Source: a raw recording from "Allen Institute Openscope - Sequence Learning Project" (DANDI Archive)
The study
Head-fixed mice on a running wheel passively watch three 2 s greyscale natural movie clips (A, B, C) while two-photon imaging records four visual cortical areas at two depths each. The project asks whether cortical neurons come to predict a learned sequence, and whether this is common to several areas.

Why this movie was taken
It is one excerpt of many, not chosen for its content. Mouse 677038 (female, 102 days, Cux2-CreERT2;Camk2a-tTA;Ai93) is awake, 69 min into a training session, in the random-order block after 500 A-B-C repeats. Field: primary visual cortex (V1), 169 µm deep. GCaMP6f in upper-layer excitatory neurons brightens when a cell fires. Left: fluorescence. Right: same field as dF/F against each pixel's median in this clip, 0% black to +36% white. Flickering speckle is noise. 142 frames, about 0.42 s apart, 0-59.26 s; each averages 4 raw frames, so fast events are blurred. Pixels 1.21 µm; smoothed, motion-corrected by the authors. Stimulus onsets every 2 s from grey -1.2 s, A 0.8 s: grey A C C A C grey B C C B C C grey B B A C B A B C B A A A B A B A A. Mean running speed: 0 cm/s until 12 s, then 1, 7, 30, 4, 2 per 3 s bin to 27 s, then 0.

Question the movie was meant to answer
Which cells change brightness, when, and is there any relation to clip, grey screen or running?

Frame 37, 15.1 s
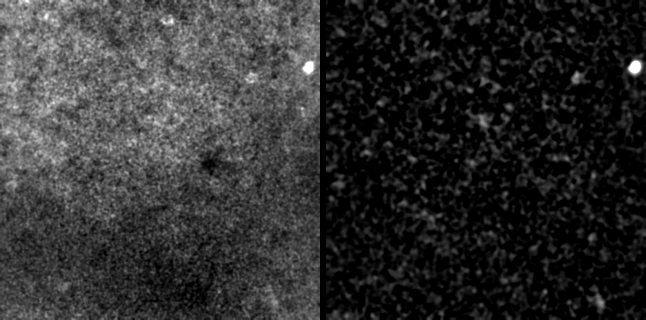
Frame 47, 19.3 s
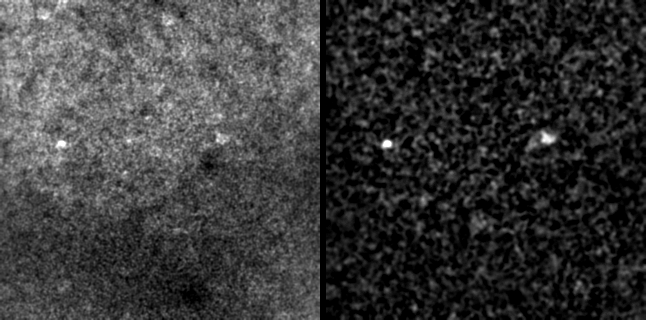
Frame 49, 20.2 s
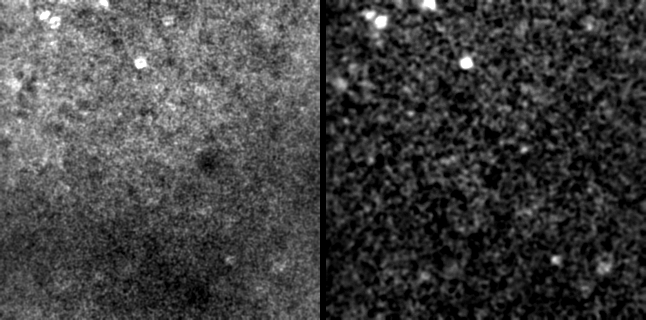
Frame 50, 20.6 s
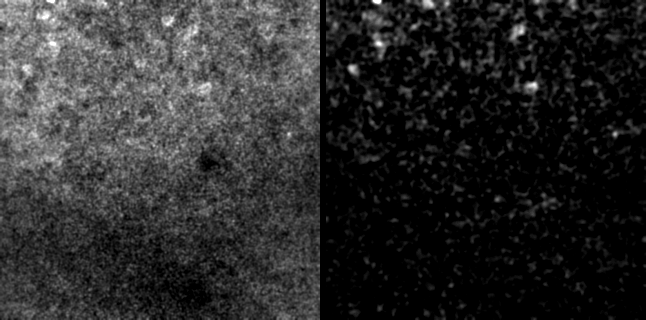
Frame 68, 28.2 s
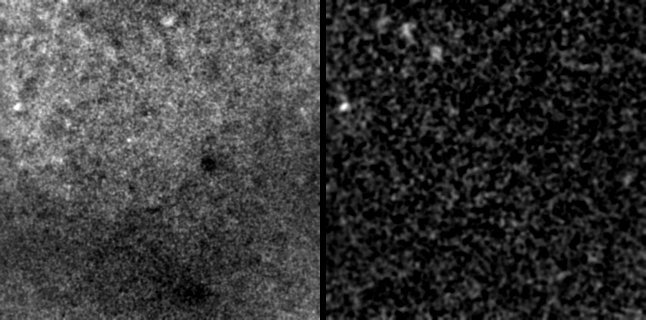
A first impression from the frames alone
A late-B group of four separated neurons appears together in two back-to-back B clips, then returns only in fragments. Seen: at 28.2 s (1.4 s into B) and 30.3 s (1.5 s into the next B), spots rise at the same four places: left edge, two upper-left sites and, faintly the first time, the lower right edge. At 40.3 s (1.5 s into B) only the left-edge and right-edge members are clear. At 36.6 s only the left-edge one is clear, and at 44.1 s only one upper-left member. The notes treated the left-edge cell's companions as not fixed; matching positions across the sheets suggests a fixed pool that is partly recruited. Inference: a distributed ensemble driven by one moment of clip B, with members dropping out by trial. The fullest versions come in consecutive B clips just after the running bout, so short-term facilitation or a slow state after running could be involved. Independent tuned cells that fail independently are the simpler alternative.

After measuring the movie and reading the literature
Scattered film-tuned cells coincide in two showings
In a mouse's visual cortex, four widely spaced cells that fire late in one short film clip all fired in two back-to-back showings, as did three more cells, but across the other seven showings they came and went independently, so a fixed team of cells is not shown.

What was seen is real. Four separated upper-layer V1 cells, up to 350 µm apart, brighten late in clip B and all four do so in 2 of 9 B showings, the back-to-back ones at 26.8 and 28.8 s (z 4.0-11.1). Singly they succeed in 5, 4, 3 and 2 of 9, and no large event begins outside B. The reader missed the right cell at B12.8, before running, and the left cell at B54.8. Drift, repeated frames and saturation do not explain it. Averaging four raw frames blurs onset times to about 0.4 s but cannot join cells 350 µm apart; the dF/F projection was not used for the traces. The 59 s excerpt, with nine B showings, is the main limit.

The tests that a fixed, partly recruited ensemble needs came out against it. Without the two full showings, success is uncorrelated among the four cells (r -0.07) and among a seven-cell pool (r 0.00), and all 11 spaced B-tuned sites give r 0.07, p=0.085. The next-day recording of the same field gave p=0.002 when ROIs were placed at their best offset but 0.055 at the plain registration offset, and 0.125 when permuted within halves. I do not count it as a replication. The record-wide session test the reader asked for cannot be run on this excerpt.

What remains is one coincidence. In those two neighbouring showings, 7 of 12 B-preferring sites fired in both, where independent failure predicts about one (p=0.0002 allowing for the choice of pair); three of eight did so without the reader's cells. Blank sites show no such correlation. It is not a field-wide gain: other cells fired at B18.8, and the field-wide rise was smallest at B28.8.

The proposed causes are unproved. Back-to-back showings of a clip evoke more similar patterns here and in area AM of the same mouse, but unevenly in two other mice, and the second showing recruits no more cells, which argues against facilitation. The running idea rests on one bout. Gaze and pupil, which drift slowly, are untested because these files hold no eye data.

Weak shared variability appears in 12 of 14 clip-tuned pools over six movies, with only one surviving correction, as known work would lead one to expect (PMC4534383; PMC9481246). The nearest opened paper, PMC8397750, already describes time-locked, variable movie episodes shared across V1 neurons. This is a small, ordinary case of it.

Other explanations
Probabilities overlap, because 1-3 are possible causes within the best explanation.
1. Slow gaze or pupil state shared by neighbouring showings, about 35%. For: affects a subset and makes adjacent showings alike. No eye data, cannot be run.
2. Fully independent cells plus coincidence, about 20%. For: r about 0 outside the one pair. Against: 7 of 12 in that pair.
3. Facilitation by immediate repetition, about 10%. For: adjacent same-clip showings are more similar in main (+0.21, p=0.003-0.004; rank +0.11, p=0.012) and AM (+0.45, p below 0.001). Against: no more cells on the second showing (main 8 then 8; AM 0,4,3; 2,1,3; 7,1,6), and B26.8, after grey, was already full.
4. After-running state, about 10%. One bout only. Against: R at B12.8 and L at B34.8-54.8 fire away from running; next day the cells are silent in the second half under sustained running (confounded with time).
5. Surprise after A-B-C training, about 5%: both full showings were out of order (after grey, after B), one each.
6. A fixed ensemble partly recruited, as the reader proposed, about 10%: contradicted by independence in the other seven showings.
7. Motion, focus, light leak or display, below 3%. A single global gain is disfavoured: 15-16 other ROIs fired at B18.8 and the field-wide B rise was smallest at B28.8.

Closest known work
Nearest opened: PMC8397750 (passages): mouse V1 two-photon with repeated natural movies; sparse, time-locked episodes, components shared across neurons, gain varying between trials and weeks. Same: late-clip, time-locked, unreliable episodes. Differs: weeks rather than neighbouring 2 s showings. Left as new: only one small example of many cells coinciding in two consecutive showings.
PMC9481246 (passages opened): V1 similarity between repeats of a movie follows pupil and behavioural state, also within blocks. Differs: Neuropixels, 30 s movie, whole population.
PMC4534383 (passages opened): V1 trial-to-trial variability is largely shared (gain plus offset). Differs: gratings and plaids, whole-population factors.
Abstract only: PMC8376248 (V1 ensembles over weeks), PMC12685297 (differing ensembles for the same sound), PMC8397766 and PMC9731438 (drift).

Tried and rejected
- Co-success outside the best pair: absent (r -0.07 and 0.00).
- Next-day replication: p=0.002 at best-fit ROI offset, p=0.055 at plain offset; within halves p=0.011 and 0.125; three nominated cells alone p=0.015 to 0.35. All four nominated positions: p=0.02 free, 0.10 within halves. Not counted as a replication.
- L, (27,223) and (62,100) next day: no clear L events, the others fire outside late B; plane or identity uncertain. The right cell registers poorly (r 0.55).
- Clip-tuned pools in all movies: r from -0.08 to 0.15, 12 of 14 positive, p below 0.05 in rec_16015476 B, rec_16014645 C, rec_16015306 C; only the last passes correction for 14 tests. Main A, B and C do not pass.
- Back-to-back similarity as a general law: rec_16015550 loses it under rank and binary measures; rec_16015476 keeps it overall, but its single quiet pair shows none.
- Carry-over of calcium: adjacent different clips give -0.01 in main but 0.14 in AM, so it may add in AM.
- Selection: ROIs were chosen for large events, and the seven-cell pool was found in the same data.

